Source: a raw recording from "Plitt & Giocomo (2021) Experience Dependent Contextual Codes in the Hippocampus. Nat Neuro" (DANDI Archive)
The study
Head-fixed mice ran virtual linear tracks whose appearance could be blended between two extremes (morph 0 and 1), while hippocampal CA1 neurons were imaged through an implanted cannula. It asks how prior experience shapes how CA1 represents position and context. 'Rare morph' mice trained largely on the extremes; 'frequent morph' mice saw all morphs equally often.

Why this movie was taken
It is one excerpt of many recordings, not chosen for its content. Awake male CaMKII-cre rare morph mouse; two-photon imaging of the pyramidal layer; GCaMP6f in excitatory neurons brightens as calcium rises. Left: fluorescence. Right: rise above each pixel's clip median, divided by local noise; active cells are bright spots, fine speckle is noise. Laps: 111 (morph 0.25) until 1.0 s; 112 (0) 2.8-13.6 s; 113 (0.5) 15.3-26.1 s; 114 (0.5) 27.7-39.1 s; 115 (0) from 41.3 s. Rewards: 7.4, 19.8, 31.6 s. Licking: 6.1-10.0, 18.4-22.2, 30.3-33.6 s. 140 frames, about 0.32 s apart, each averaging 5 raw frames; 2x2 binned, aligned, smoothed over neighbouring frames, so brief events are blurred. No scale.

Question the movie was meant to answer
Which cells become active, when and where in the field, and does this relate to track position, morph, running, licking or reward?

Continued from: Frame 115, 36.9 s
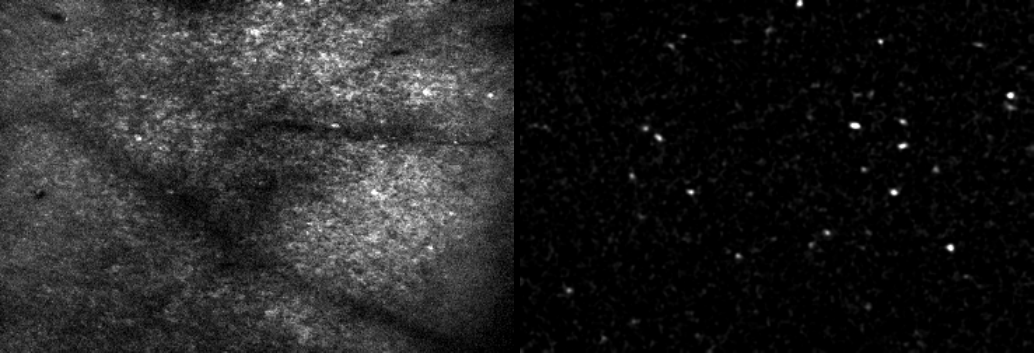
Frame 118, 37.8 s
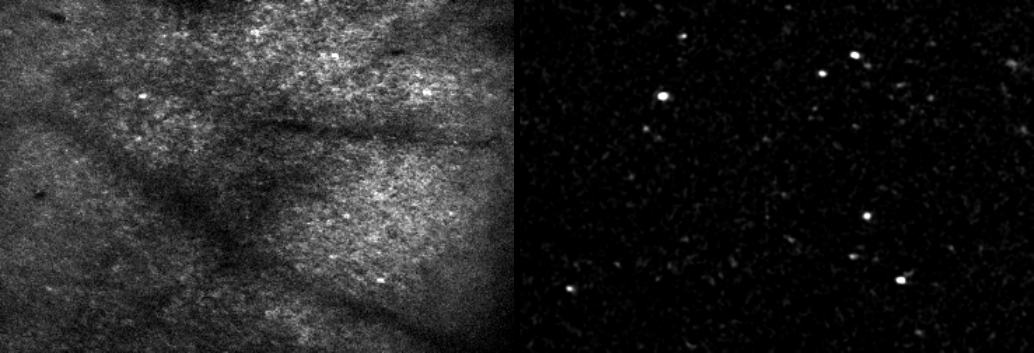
CA1 begins to bring back lap 113's late-track cells as lap 114 enters its last two seconds, with overlapping bursts that fit the mouse running through successive fields. The upper margin soma is nearly lost by 37.2 s, the one near the right edge by 37.5-37.8 s, and the one by the horizontal vessel fades to faint by 37.8 s. A soma well above that vessel is strong from 37.2 s, and others in and at the lower edge of the right-hand patch follow by 37.8 s.

In the upper left, the close pair peaks around 37.2 s and is faint by 37.8 s, while a third soma above them rises to become the strongest. It is the cell that led at 24.3 s: it fires near 350 cm in lap 113 and 360-375 cm now. A soma beyond the diagonal vessel, active from 36.2 s and strongest at 37.5 s, is another returning member, near 335 cm then and 357 cm now. The prediction made at 24.3 s is therefore met for two of that group's main cells; the ones by the central vessels and higher beyond the diagonal vessel stay silent. Both laps are morph 0.5, so position within this scene explains the returns better than licking or reward, which fell at different distances along the two laps.

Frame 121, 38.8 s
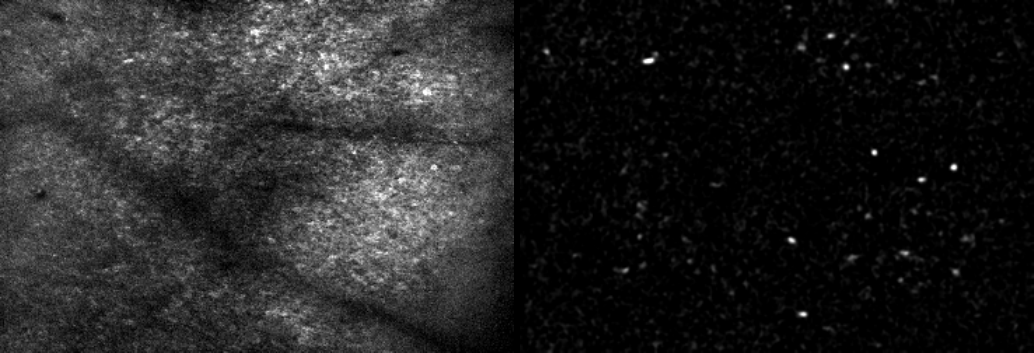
CA1 replays lap 113's closing sequence as lap 114 nears its end at 39.1 s: many of the same neurons fire again at about the same distances along the morph 0.5 track. The strong upper left soma dims through 38.2-38.5 s and is lost by 38.8 s, as in lap 113 ahead of the lap-end cells. The strongest soma of lap 113's lower right patch fires at 38.2-38.5 s, the two patch cells that flared together at 25.5 s return at 38.2-38.8 s, and one above the horizontal vessel, one below the lower vessel and, weakly, one at the upper margin also come back. The match across the active population is far above that between unrelated moments, while lap 112's end, at morph 0, shows none. These cells are therefore behaving as place cells whose fields hold across two laps of the same scene, and since the mouse is running past 400 cm without licking or reward, neither can drive them.

The return is partial. The soma now active by the central vessels from 38.2 s is far from the one that bridged lap 113's end and is a different cell; that one stays near baseline. An elongated upper left signal, from 38.5 s, may be two touching somata.

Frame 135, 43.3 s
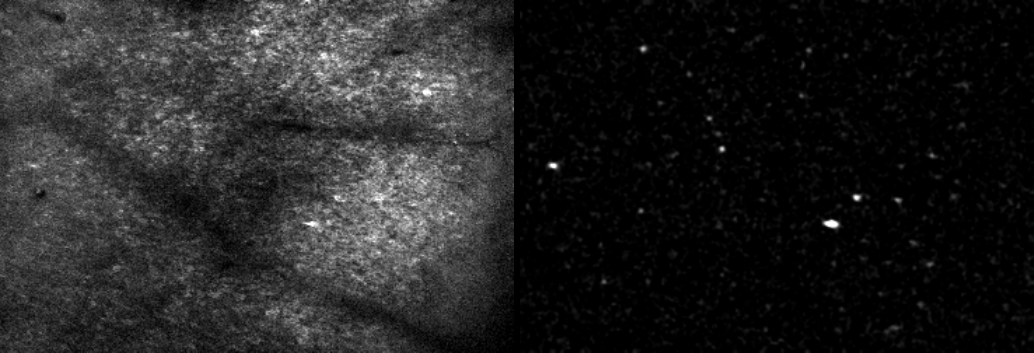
CA1 drops its lap-end group as lap 114 finishes and, a few seconds later, starts to bring back cells from the opening of lap 112, the last lap at morph 0. The strong cells of 38.8 s are lost or near baseline by 39.5 s. Two somata near the right edge stand out at 39.5 s and are lost by 40.4 s; the upper one also fired just after lap 113's end, so tuning to the lap's end or transition is likely for it. A different upper margin cell flares at 39.8 s, but the small one that fired in the three earlier gaps stays silent. Three other somata lead at 40.4 s, mostly gone or weak by 41.7 s.

In lap 115 two weak patch somata fire at 41.7 s, near 30 cm, as they did at 3.2-3.6 s in lap 112. Another patch soma is strong at 42.7-43.0 s, near 120 cm, exactly where it fired at 4.2-4.5 s, and it was silent at that place in laps 113 and 114. This is the pattern expected if CA1 restores its morph 0 map. A lower neighbour joins it and dominates 43.3 s, bright in raw fluorescence too; it also fired in lap 113 near 190 cm, so not every cell separates the scenes. The right-edge cell at 42.7 s is not the one that fired early in lap 112.

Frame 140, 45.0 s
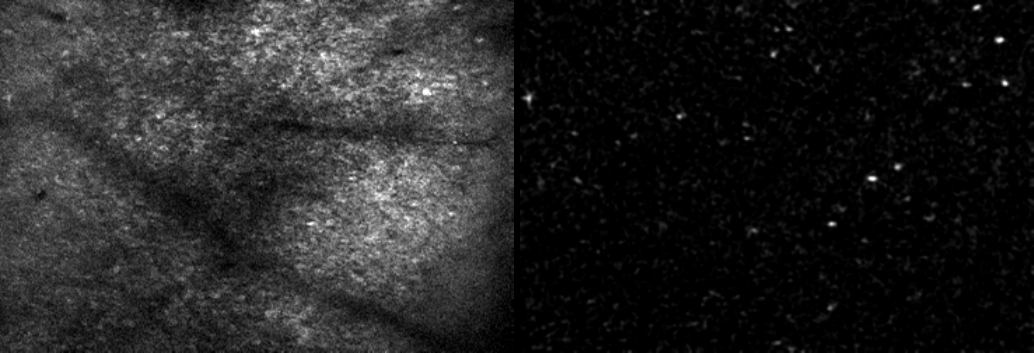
CA1 continues to repeat part of lap 112's sequence as the mouse moves on through lap 115, also morph 0, at nearly 70 cm/s. The dominant patch soma holds through 44.0 s, then declines until it is weak at 45.0 s, so it probably stopped firing around 44 s, leaving calcium clearance and GCaMP6f decay. Its upper neighbour is nearly lost by 43.7 s and the left-edge soma by 44.3 s.

An upper margin soma and one at the lower edge come up at 44.0-44.3 s, near 200-225 cm, and both fired near 195 cm in lap 112. At the left margin, a cell that burst strongly at 6.5-7.4 s, around 265 cm, is rising again at 275 cm as the excerpt ends. The returning cells are weaker than before and others are new: in the upper right, one soma appears at 43.7 s, peaks at 44.0 s and fades as a close neighbour nearer the edge takes over from 44.3 s, and two patch somata follow by 44.6 s. The sequence is therefore recognisable but partial, as expected of place cells that vary from lap to lap.

Smoothing makes the last two frames nearly identical, so they cannot show sustained firing. The excerpt ends without licking or reward in this lap.

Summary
CA1 pyramidal neurons fire sparsely: each is driven by CA3 and entorhinal input under local inhibition, commonly within one stretch of track. GCaMP6f reports the calcium entering with spikes and outlasts the firing. Throughout the movie, small groups of scattered somata took turns, usually about ten to fifteen clearly active at once, with staggered, overlapping bursts lasting about a second. Turnover continued through lap ends and the gaps between laps, while the mouse kept running.

Parts of the sequence repeated. The cells that opened lap 113 and closed it fired again at about the same distances in lap 114, also morph 0.5 (15.5 and 28.1 s; 24.3-26.1 and 37.5-39.1 s). Cells from the first half of lap 112 returned in lap 115, also morph 0 (3.2-6.8 and 41.7-45.0 s).

The clearest change in the number of active cells came with stopping. In laps 112 and 114 ten or more cells stayed active through the first second of licking; they fell to a handful by 7.8 s and to none by 32.7 s, once the mouse stood still. In lap 113 the group thinned as it braked, before reward, leaving a few strong, sustained bursts (21.7 s). Larger groups returned by 11.6, 23.3 and 34.9 s as it ran on. No reward evoked a broad surge.

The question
The movie largely answers it. Active somata are scattered across the sheet, with many in the bright right-hand patch, where cells are probably better seen. Which cells fire relates to track position: of 21 strong somata from the last two seconds of lap 113 and the second after it, nine fired again within a second of the matching moment in lap 114, against fewer than one expected from unrelated times. It also relates to morph. The same-morph pairs 113/114 and 112/115 match, whereas lap 112 shows almost no match to laps 113 and 114 at the same positions. Drift over time cannot explain this, because laps 112 and 115 match across two intervening laps. In another recording from this mouse, two morph 0 laps matched well and neither matched the morph 1 lap between them. The sharing is not absolute: one late-track cell fired in both laps 112 and 114. How many cells fire relates most to running; reward did not start the lulls of laps 113 and 114. Running and release from licking still coincide at each recovery. With so few laps the morph effect is suggestive, not proven.

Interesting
First, laps 113 and 114 share their opening and closing sequences but hardly any cells in between (about 75-325 cm). I am confident of the mismatch. The different stopping points (289 and 231 cm) could disturb the middle, or an ambiguous scene could be read differently on each lap. Many morph 0.5 laps with a fixed reward site would separate these.

Second, two somata stayed strongly active during the stop in lap 113 while most others were quiet (21.7 s). Neither returned when the mouse passed the same 289 cm running in lap 114, nor when it stopped at 231 cm, so they are neither simple place cells nor simple reward cells; firing to a conjunction of place and stopping, or chance, remains. One of them is bright in raw fluorescence even when inactive, probably through high expression or resting calcium. Moving or omitting rewards would test the first point, and a co-expressed red reference the second.

Third, close neighbours sometimes fired together or in succession (25.2 s, 43.7-44.3 s). A large study found no extra similarity between the fields of neighbouring CA1 place cells and warns of signal bleed-through [PMC12933062], so chance or spread is likely. Correlation against distance, with neuropil correction over many laps, would test it.

